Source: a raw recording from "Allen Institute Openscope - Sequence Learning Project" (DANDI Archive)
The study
Head-fixed mice on a wheel passively watch three 2 s greyscale natural movie clips (A, B, C) while a multi-plane two-photon microscope images four visual cortical areas at two depths each. Random-order sessions come before and after training with the fixed order A-B-C. The study asks whether cortical neurons come to predict a learned sequence, and whether several areas share this.

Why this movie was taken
It is one excerpt of many, not chosen for its content, from a training session (repeats 285-295 of 500, 28 min in; two earlier training sessions). Awake female mouse 688425, 148 days, Cux2-CreERT2;Camk2a-tTA;Ai93, with GCaMP6f in upper-layer excitatory neurons (brighter when a cell fires). Primary visual cortex, 175 µm deep, single plane. Left: fluorescence, fixed contrast. Right: same field as dF/F against each pixel's clip median, 0% black to +35% white, so decreases are not shown; speckle is noise. 142 frames, 0-59.32 s, about 0.42 s apart, each averaging 4 raw frames, so fast events are blurred. 1.21 µm/pixel; motion-corrected, cropped, smoothed. Clips run back to back: A at -1.2 s, B 0.8, C 2.8, A 4.8, and so on, with no grey gaps. Running speed is 0 throughout. The authors' cell segmentation failed here.

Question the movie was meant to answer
Does fluorescence change in any cells during the repeated sequence, and if so, when, where and with what relation to clip onsets?

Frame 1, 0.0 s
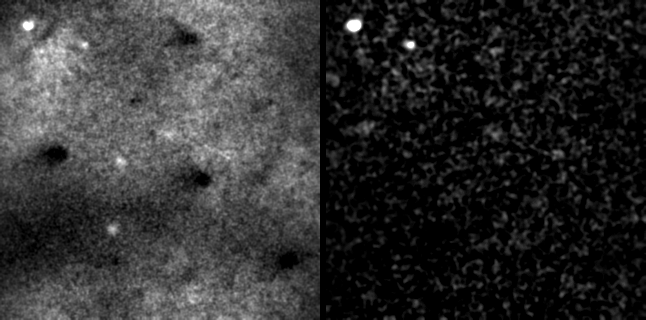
This is layer 2/3 of primary visual cortex in an awake, stationary mouse. Excitatory neurons here combine input from the eye, relayed through thalamus and layer 4, with recurrent and feedback input from other cortical areas. When a neuron fires, calcium enters through voltage-gated channels and binds GCaMP6f, which brightens within tens to hundreds of milliseconds and fades over roughly a second, so each flash is a delayed, smoothed trace of spiking. The experiment asks whether cells respond at fixed points in the repeated A-B-C sequence, and whether training makes any of them predictive.

Clip A has been playing for 1.2 s. Two neighbouring compact sources, probably cell bodies or thick dendrites, are well above their own medians, so they are probably active or still clearing calcium from recent spikes. Two other bright spots barely register in dF/F. The upper one is near its usual level, but the lower is about a quarter below its clip median, a deficit dF/F does not display, so it is probably quiet now. A thin process, probably a dendrite, shows faintly mid-field. Most of the tissue glows diffusely, as expected of neuropil, and the dark, unlabelled holes are probably blood vessels. Activity is therefore sparse, and one frame cannot tie it to clip A.

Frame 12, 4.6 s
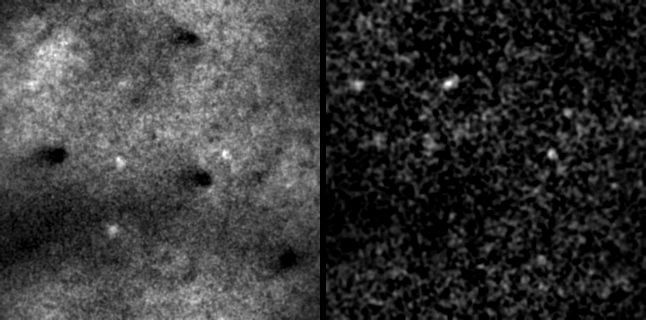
The network is handing activity from one small set of neurons to another, not holding one group active. Both sources lit at the start have faded, the weaker by 0.8 s and the brighter by 1.7 s, as expected when firing stops and calcium is cleared. Their different time courses suggest separate cells. Other roughly soma-sized sources then flash: one at 1.7 s and several at 2.5 s during clip B, a strong one at 2.9 s, two more at 3.4 s and others at 3.8 to 4.6 s during C. Natural movies drive V1 sparsely because each cell prefers particular features in its receptive field, but spontaneous firing could look the same.

The 2.9 s flash comes only about 0.1 s into C, so late-B drive, spontaneous firing or anticipation are all possible; only repeats can separate them. At 4.2 s, 1.4 s into C, a spot lights strongly at the end of the earlier thin process, possibly the same neuron, and it is weaker by 4.6 s. The two steady bright cells change little, probably reflecting high indicator content.

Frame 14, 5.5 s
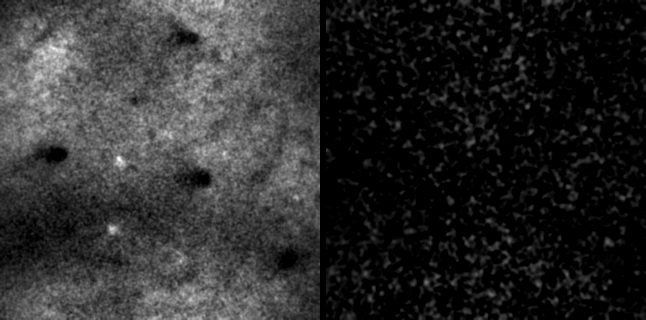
The local network has gone quiet early in clip A, which began at 4.8 s. The cells that flashed at the end of C have lost their signal by 5.0 s, and by 5.5 s no compact source stands clear of the noise. Loss within one 0.42 s step fits brief bursts of a few spikes, because GCaMP6f clears small calcium transients that quickly. At 5.0 s only weak patches remain, too close to the noise to call responses to A.

The diffuse glow has also dipped, with much of the field below its median by 5.5 s. Neuropil sums calcium in many axons and dendrites, so this probably means less shared input or recurrent activity. A small axial shift could also dim the field, though the two steady bright cells stay visible, arguing against a large one. Whether this lull belongs to A's opening or is a spontaneous fluctuation can be tested at the next A, at 10.8 s.

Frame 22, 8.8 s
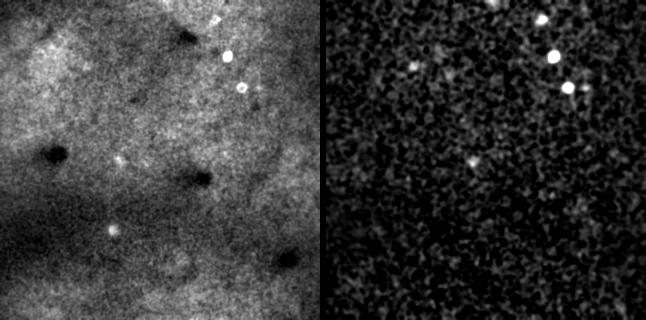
Primary visual cortex starts to reuse its neurons at the same points of the sequence. The cell that was brightest at 0.0 s, late in the previous A, fires again at the same place: weakly at 5.9 s, most strongly at 6.3 s, 1.5 s into A, and its calcium is almost cleared by 7.2 s. Its fainter neighbour lights with it again at 5.9 to 6.3 s. The local network then stays quiet through B's opening, so the lull is not specific to A's start; at 7.6 s the cell seen at 1.7 s brightens weakly, at nearly the same point of B.

By 8.4 s two sources light, one with a faint process beside it. The brighter, also active at 2.5 s late in the previous B, is gone by 8.8 s, when three stronger sources appear together. Two of these are ring-shaped in the raw fluorescence, as expected of cell bodies whose nuclei exclude GCaMP6f. The diffuse glow rises too, so shared input or recurrent activity has probably increased.

One of the three is the cell that flashed at 2.9 s, so a B-to-C event has recurred in one neuron. With C starting at 8.8 s, late-B drive, very early C drive, anticipation or spontaneous firing could each explain it. Two repeats make clip locking likelier but could still be chance.

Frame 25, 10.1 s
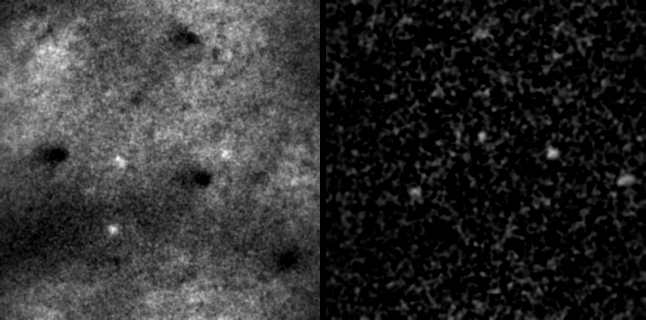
The burst at the B-to-C change is ending, and its cells drop out at different times. By 9.3 s the uppermost has faded and the lower ring-shaped cell is weak, while the middle one stays strong until 9.3 s, then is weaker at 9.7 s and almost gone by 10.1 s. That cell probably fired more spikes, or fired on into C, although clipped dF/F hides its peak. At 9.3 s, 0.5 s into C, a mid-field source also lights where one of the 3.4 s pair did, again early in C.

At 9.7 s, 0.9 s into C, a thin, beaded process lights obliquely across mid-field and is almost dark one frame later. It is probably a dendrite whose cell body lies outside this plane. Back-propagating spikes or local synaptic input could each admit calcium along it. It slants the other way from the faint process at 0.0 s, so it is probably a different one.

A small source beside the central vessel remains modestly active from 9.7 to 10.1 s, at the place that lit at 4.2 s in the previous C, so this neuron may favour the middle of C. The diffuse signal has fallen again, so shared network activity has probably subsided mid-C.

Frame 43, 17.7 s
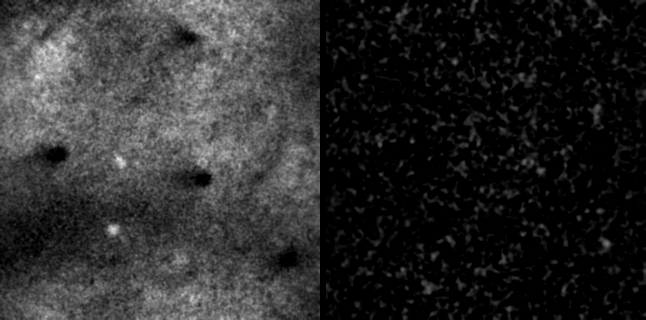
The network is cycling through neurons it has already used, each at its own point in the sequence. The late-A cell fires again at 12.2 to 12.6 s, the third A in a row. The cell of 1.7 s saturates the scale at 13.5 s, 0.6 s into B. Two cells of the 8.8 s burst light again at 14.7 s, just before C, and one is still strong at 15.1 s. A cell beside a vessel fires strongly at the C-to-A change at 10.9 s and again at 16.8 s, with a partner across the field each time. Another cell fires late in C (16.4 s). Such timing is expected if particular clip features drive each cell; because the order is fixed, prediction would look the same.

The diffuse glow falls during A once more: it is lowest at 11.8 s, 1.0 s into A, and is falling again at 17.7 s. Shared input to this patch probably drops then, or inhibition rises.

At 11.4 s the lower steady cell brightens by about a third in one step and decays over some 2 s, while its upper neighbour does not change. That favours spiking over an axial shift. The dF/F hides most of it because the cell starts well below its median.

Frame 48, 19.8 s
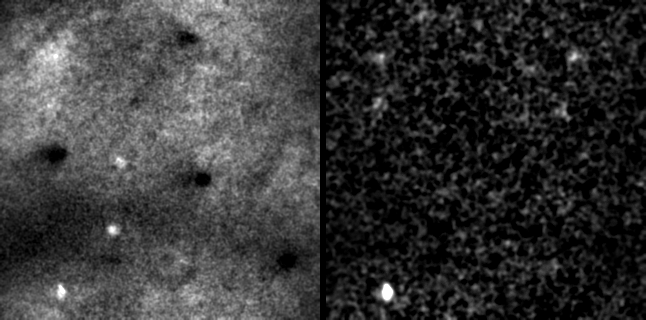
One neuron now fires strongly mid-B as the local network recovers from its lull. A compact source lit at 19.4 s, 0.6 s into B, is far above its median at 19.8 s. Its calcium is still building, so spiking has probably continued or strengthened. It is the same cell that fired at 1.7 s, weakly at 7.6 s, and at 13.5 s, so it has now been active 0.6 to 1.0 s into four consecutive Bs, with variable strength. A B feature probably drives it. Four fainter patches and a brighter diffuse glow accompany this flash, so shared input has probably risen too.

The late-A cell, in contrast, stays near baseline through this A, the first it has skipped, so locking here is probabilistic. In other work, V1 responses to repeated natural movies are brief episodes with stable timing but variable strength [PMC8397750].

At 18.1 s, 1.3 s into A, the lower steady cell brightens by nearly 30% in one step and then fades over more than a second, while its neighbour does not change. Spiking explains that better than an axial shift. The tissue stays dim from 17.7 to 18.9 s, so the lull extends from A into B's first moments.

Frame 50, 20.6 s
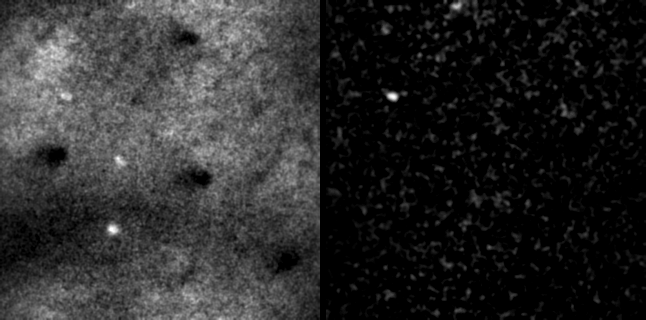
Activity passes from a mid-B neuron to a late-B neuron. The cell that flashed at 19.8 s is much dimmer by 20.2 s and dark by 20.6 s, so its burst ended soon after that frame. As it fades, a compact source far across the field lights strongly at 20.2 s, 1.4 s into B. It is still lit but dimmer at 20.6 s, as expected of calcium being cleared after a brief burst. A faint extension beside it at 20.2 s overlies a patch already weakly active at 19.8 s, perhaps its own dendrite or an adjacent cell.

This late-B cell lit at the same place at 2.5 and 8.4 s and more weakly at 14.3 s, each time 1.5 to 1.7 s into B. It has therefore fired late in four consecutive Bs, and the mid-B cell has preceded it each time. The two probably respond to successive features of B, so the clip is represented by a relay of different neurons.

The diffuse glow has fallen by 20.6 s, so shared input has probably dropped although one cell remains lit. The accompanying population rise varies between repeats more than the timing of these cells does.

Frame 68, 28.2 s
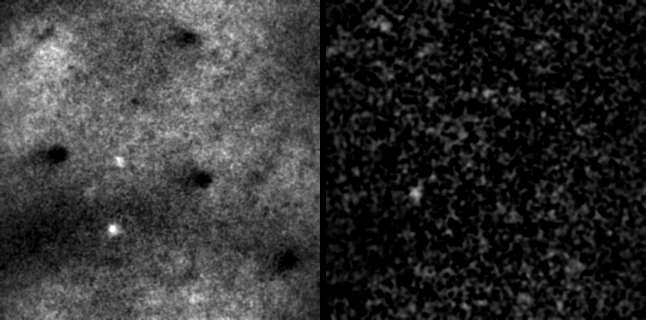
The network skips one of its usual events, then replays several. The two B-to-C cells stay silent as C begins at 20.8 s. At 22.7 s, just before A, the cell beside a vessel that fired at 10.9 and 16.8 s fires a third time at the C-to-A change, along with two other strong sources and its weaker partner. The late-A cell returns, weakly, at 24.4 s, and the mid-B cell, also weakly, at 25.7 s.

By 26.9 s, 0.1 s into C, the B-to-C pair saturates the dF/F scale; these are the same two neurons that fired at 8.8 and 14.7 s. Short or faint streaks beside them are probably dendrites filling with calcium. Both are still strong at 27.3 s and dark by 28.2 s. One is faintly raised at 26.5 s, so spiking probably began late in B, although frame averaging could include a fast C-onset response.

The tissue is dim at 21.5 s, early in C, and again from late A into early B (24.0 to 25.2 s), so lulls are commonest but not confined there. At 28.2 s one modest source remains, 1.4 s into C, at a place that also lit late in C at 10.5 s.

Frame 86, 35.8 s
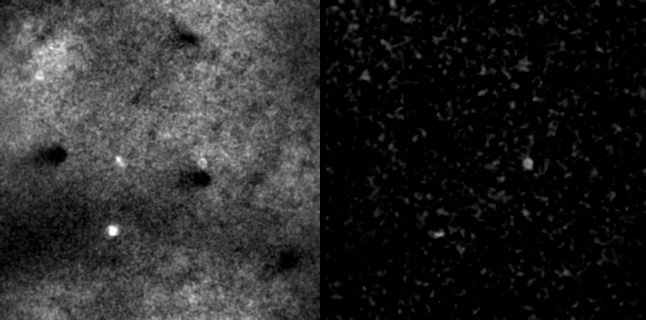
The sequence of locked neurons now runs through almost completely. The cell beside a vessel fires at the C-to-A change at 29.0 and 34.9 s, the late-A cell and its neighbour at 30.3 s, the mid-B cell at 31.6 s, the late-B cell at 32.4 s and the B-to-C pair weakly at 32.8 s. The source lit at 28.2 s, 1.4 s into C, persists to 28.6 s and lights again at 34.5 s, 1.7 s into C. With its earlier flash at 10.5 s, a late-C feature probably drives this neuron. Several cells recurring in order are hard to ascribe to chance or spontaneous firing, but the fixed order leaves clip drive and learned expectation unseparated.

Not everything follows the clips. At 33.2 s, 0.4 s into C, the lower steady cell brightens along with a ring-shaped soma. The steady cell had also jumped at 31.1 s, early in B, so its bursts are not tied to one phase.

The glow drops in A again (29.4, 35.3 to 35.8 s) and stays low from late A to mid-B (30.7 to 32.0 s). The upper steady cell does not dim with it, so reduced shared input is likelier than axial movement. The ring-shaped cell beside the central vessel at 35.8 s is therefore probably firing.

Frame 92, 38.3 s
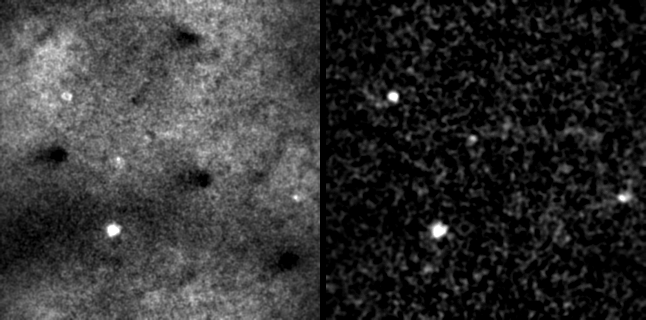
The lower of the two steady bright cells now gives the most sustained event so far. Modestly raised from 36.2 s in A through 37.0 s, it jumps above the dF/F scale at 37.4 s, 0.6 s into B, and stays there through 38.3 s. Its steady neighbour does not rise with it and the diffuse glow is not low, so spiking is likelier than an axial shift. Its brightness therefore reflects more than high indicator content. Repeated spikes probably sustain the calcium, but it may also clear slowly: the cell looks filled rather than ring-shaped, as cells overloaded with GCaMP can. It also jumped in earlier Bs, but in As and Cs too, so it does not follow one clip.

Elsewhere the clip-locked neurons keep their places. The late-A cell lights at 36.2 to 36.6 s, with two others at 36.6 s; all are nearly dark by 37.0 s. Different sources follow at 37.9 s, mid-B, but the usual mid-B cell stays near baseline, its first miss. The late-B cell, ring-shaped, fires at 38.3 s, 1.4 s into B, together with a source across the field. The cell beside the central vessel is dark by 36.2 s.

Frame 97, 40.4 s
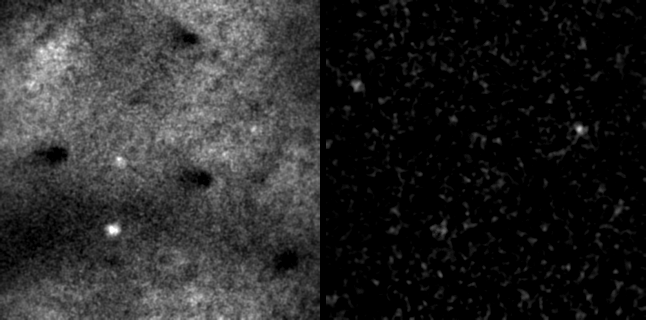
The cell that fired through B is now clearing its calcium. The lower steady neuron is still very bright at 38.7 s, then dims step by step through 39.1 and 39.5 s and is almost at its usual level by 40.0 s. This gradual decline suggests that its large, sustained load is slow to clear, or that a few late spikes continue. The two late-B cells, by contrast, are dark or faint within one frame.

As B ends, the diffuse glow rises, suggesting more shared input, and the lower cell of the B-to-C pair takes its turn. It is already raised at 38.7 s, 0.2 s before C, strongly lit and ring-shaped at 39.1 s, and almost dark by 39.5 s; its partner is only weakly active. The early start favours late-B drive or anticipation over a response to C, but frame averaging may reach across the clip change.

The source beside the central vessel lights from 39.5 to 40.0 s, mid-C, as it did at 4.2 and 9.7 s. At 40.4 s, 1.6 s into C, another source lights with a faint process, probably a dendrite. It is not the late-C cell of 28.2 and 34.5 s, but its own place was also active late in C at 28.6 s.

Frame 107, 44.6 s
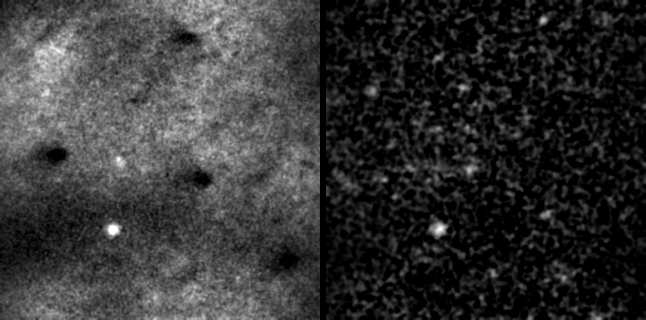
The lower of the two steady neurons fires in clip B again, but on a different schedule, which argues against precise locking. It jumps at 42.9 s, just as B starts, has dimmed at 43.3 s, then saturates the dF/F scale at 43.8 s, 1.0 s into B, and is still lit but dimmer at 44.6 s. Its upper neighbour shows no comparable rise and the diffuse glow is not low at 43.8 s, so spiking again fits better than an axial shift. The first jump precedes any likely response to B, so the cell may be firing in bursts of its own.

The clip-locked neurons respond weakly in this repeat. The C-to-A cell is silent at 40.8 s, its first clear miss since 10.9 s. The late-A cell shows only a modest flash at 42.5 s and the mid-B cell a modest one at 43.8 s. Two adjacent small sources also flash at 43.8 s; the lower lit at 37.9 s too, about 1 s into B, and only the upper remains at 44.6 s, so they are probably separate cells.

The late-C source lit at 40.4 s was dark by 41.2 s. The glow is lowest at 42.5 s, late in A, within the usual low stretch from A into early B.

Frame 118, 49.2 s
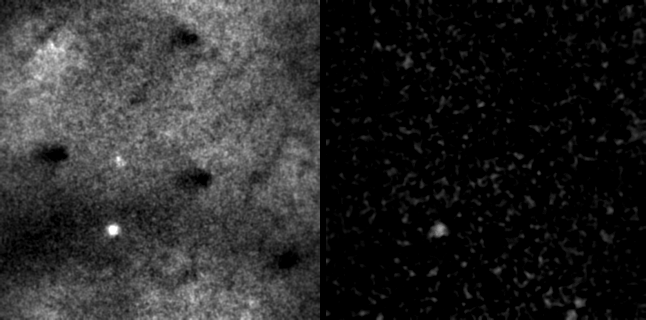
The lower of the two steady neurons fires again without regard to clip. It clears its B calcium through C and is almost at its usual level by 46.3 s, then saturates the scale at 46.7 s, late in C and shortly before A. It stays saturated through 47.5 s, dims through 48.4 s and is only faint at 49.2 s, 0.4 s into B. Its upper neighbour does not follow, so an axial shift cannot explain the flash. The cell is probably firing in irregular bursts with slow calcium clearance, perhaps driven internally.

The locked neurons are more variable here. At 45.0 s, 0.1 s into C, a mid-field source fires strongly that also lit early in C at 8.8 and 39.1 s, while the B-to-C pair is weak at best. The C-to-A cell misses a second repeat around 46.9 s. The late-A cell is back at 48.4 s, 1.6 s into A, at the same place as before, and has now fired in eight of nine As. Its phase has hardly varied although its strength has, as expected of a clip-driven response with variable gain.

Other cells fire briefly: one at the field's margin late in C (46.3 s), an adjacent pair at 47.5 s that is faint again at 49.2 s, and several with the late-A cell at 48.4 s.

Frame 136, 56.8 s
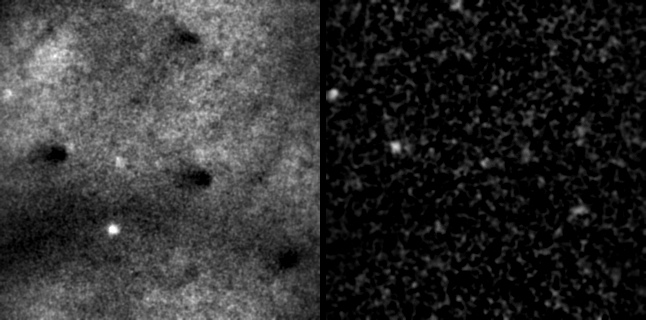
The local network now replays its locked sequence strongly. The mid-B cell saturates or nearly so at 49.6 and 55.5 s, 0.6 to 0.8 s into B, and the late-B cell fires at 50.5 s. The late-A cell climbs from 53.4 s to saturation at 54.3 s, 1.5 s into A, and is dark by 55.5 s. It has fired at one place in nine of ten As, so a feature of late A almost certainly drives it; passive viewing of a fixed order cannot by itself exclude a learned component. At 51.3 s, 0.4 s into C, two cells flash strongly where the 3.4 s pair did, and the B-to-C pair is only weak at 50.9 s.

The glow rises with that early-C burst, then collapses to its lowest so far, about 4% below median, at 52.6 s, still in C. The C-to-A cell is silent again around 52.9 s, perhaps because shared drive is so low.

The lower steady neuron, modestly active at 51.7 s, jumps at 54.7 s, late in A, and saturates at 55.1 s, again following no one clip. At 56.8 s, just before C, a source beside a vessel and another at the tissue edge light, while the usual B-to-C pair stays silent. Late-B drive, anticipation or spontaneous firing could explain them.

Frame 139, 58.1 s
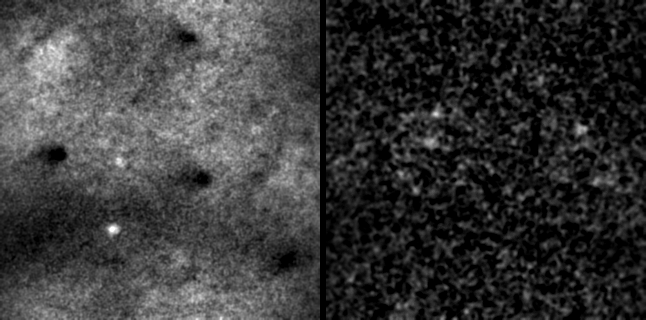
Early in clip C, activity passes from the cells that lit at the B-to-C change to one upper neuron, then gives way to weaker, more distributed activity. Both 56.8 s sources are dark by 57.2 s, so their bursts were brief. The upper cell, dark or nearly so as C began, is strongly lit 0.3 to 0.4 s into C, faint at 57.6 s and gone by 58.1 s. Its delay leaves time for a visual response to C. It is the neuron that flashed at 3.4 s and 51.3 s, also early in C, so drive by C's opening is likelier than spontaneous firing, although it responded weakly or not at all in several repeats between.

By 58.1 s, 1.3 s into C, the diffuse glow has risen and a few modest patches appear, so shared or recurrent input has probably increased. One patch lies where a faint one showed at 57.2 s, the place of the other early-C cell of 3.4 and 51.3 s. The glow is usually higher from mid-B into C than from A into early B, but it was low by 21.9 s and 52.6 s, so no single C guarantees it.

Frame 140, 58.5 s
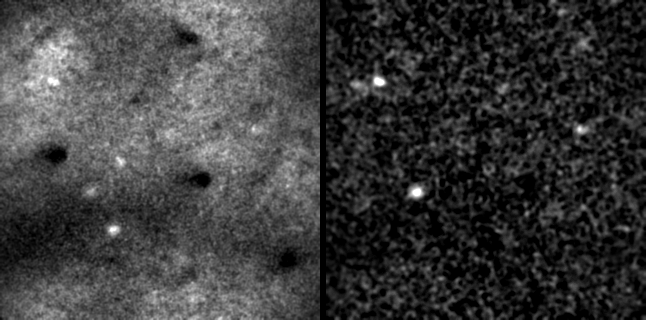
Late in C, the network concentrates its activity again: two well-separated neurons fire strongly as the weaker, distributed activity fades. The lower cell was already faintly raised at 58.1 s and exceeds the dF/F scale by 58.5 s, 1.7 s into C, so its spiking probably began earlier and then intensified. The upper cell goes from no clear signal to saturation within one step, as expected of a brief burst. A weak patch beside it could be a neighbour or part of its own arbor. Both stand out in raw fluorescence while the two steady cells barely change, so spiking fits better than an axial shift.

The two mid-field patches have faded, but a source across the field remains modestly active, at a place also lit late in C at 28.6 and 40.4 s.

The lower cell is the late-C neuron of 10.5, 28.2 and 34.5 s, firing at the same phase for a fourth time, so a late-C feature probably drives it, though it was silent in most of the intervening Cs. The upper cell has no comparable earlier flash. With A due 0.3 s later, anticipation remains possible for both.

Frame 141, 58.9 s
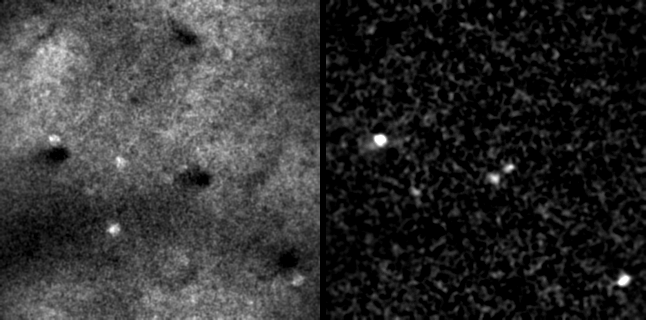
The network hands its activity to its C-to-A neurons as A begins. The upper cell of the late-C pair is dark again, and the lower one, saturated at 58.5 s, keeps only a modest residue, so both bursts ended quickly. In their place, two widely separated cells, each beside a vessel, go from no clear signal to saturation within one step. They are the same two that lit together at 10.9, 16.8 and 22.7 s, so this neuron pair has returned after three repeats in which it was silent or nearly so. A weaker adjacent pair lights next to the central vessel.

This is only 0.1 s into A, early for a visual response to develop and be reported by GCaMP6f, and at 22.7 s the same cells were lit just before A. Late-C drive or anticipation is therefore likelier than a response to A, although frame averaging blurs the onset. Such recurrence makes spontaneous firing a poor explanation.

The diffuse glow drops as these cells fire, so they need no broad rise in local activity. The vessels keep within their usual range of width and the two steady cells barely change, so an axial shift is unlikely to explain the flashes.

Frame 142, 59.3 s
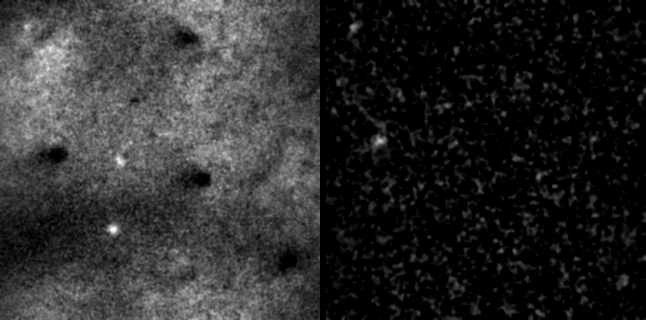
The local network falls quiet 0.5 s into A, as the cells that fired at the C-to-A change clear their calcium. The cell beside the left-hand vessel drops from saturation to a modest residue, its partner across the field is almost dark, and the weaker pair by the central vessel is gone. Loss this fast fits short bursts that did not continue into A. A faint line running toward the residual cell may be a dendrite still holding calcium, but it barely exceeds the noise.

The diffuse glow sinks further, as it has during every A. Shared input has probably dropped; the upper steady cell and the vessels give no sign of a matching axial shift. A modest signal appears at the place of the late-A cell, which also began about 0.5 s into A at 53.4 s before peaking a second later, so its late-A response may be starting.

The excerpt thus ends with sparse activity that changes hands but is not random: individual neurons return at the same points of A, B and C over ten repeats, with variable strength. Clip drive explains this most simply, and no learned prediction is shown.

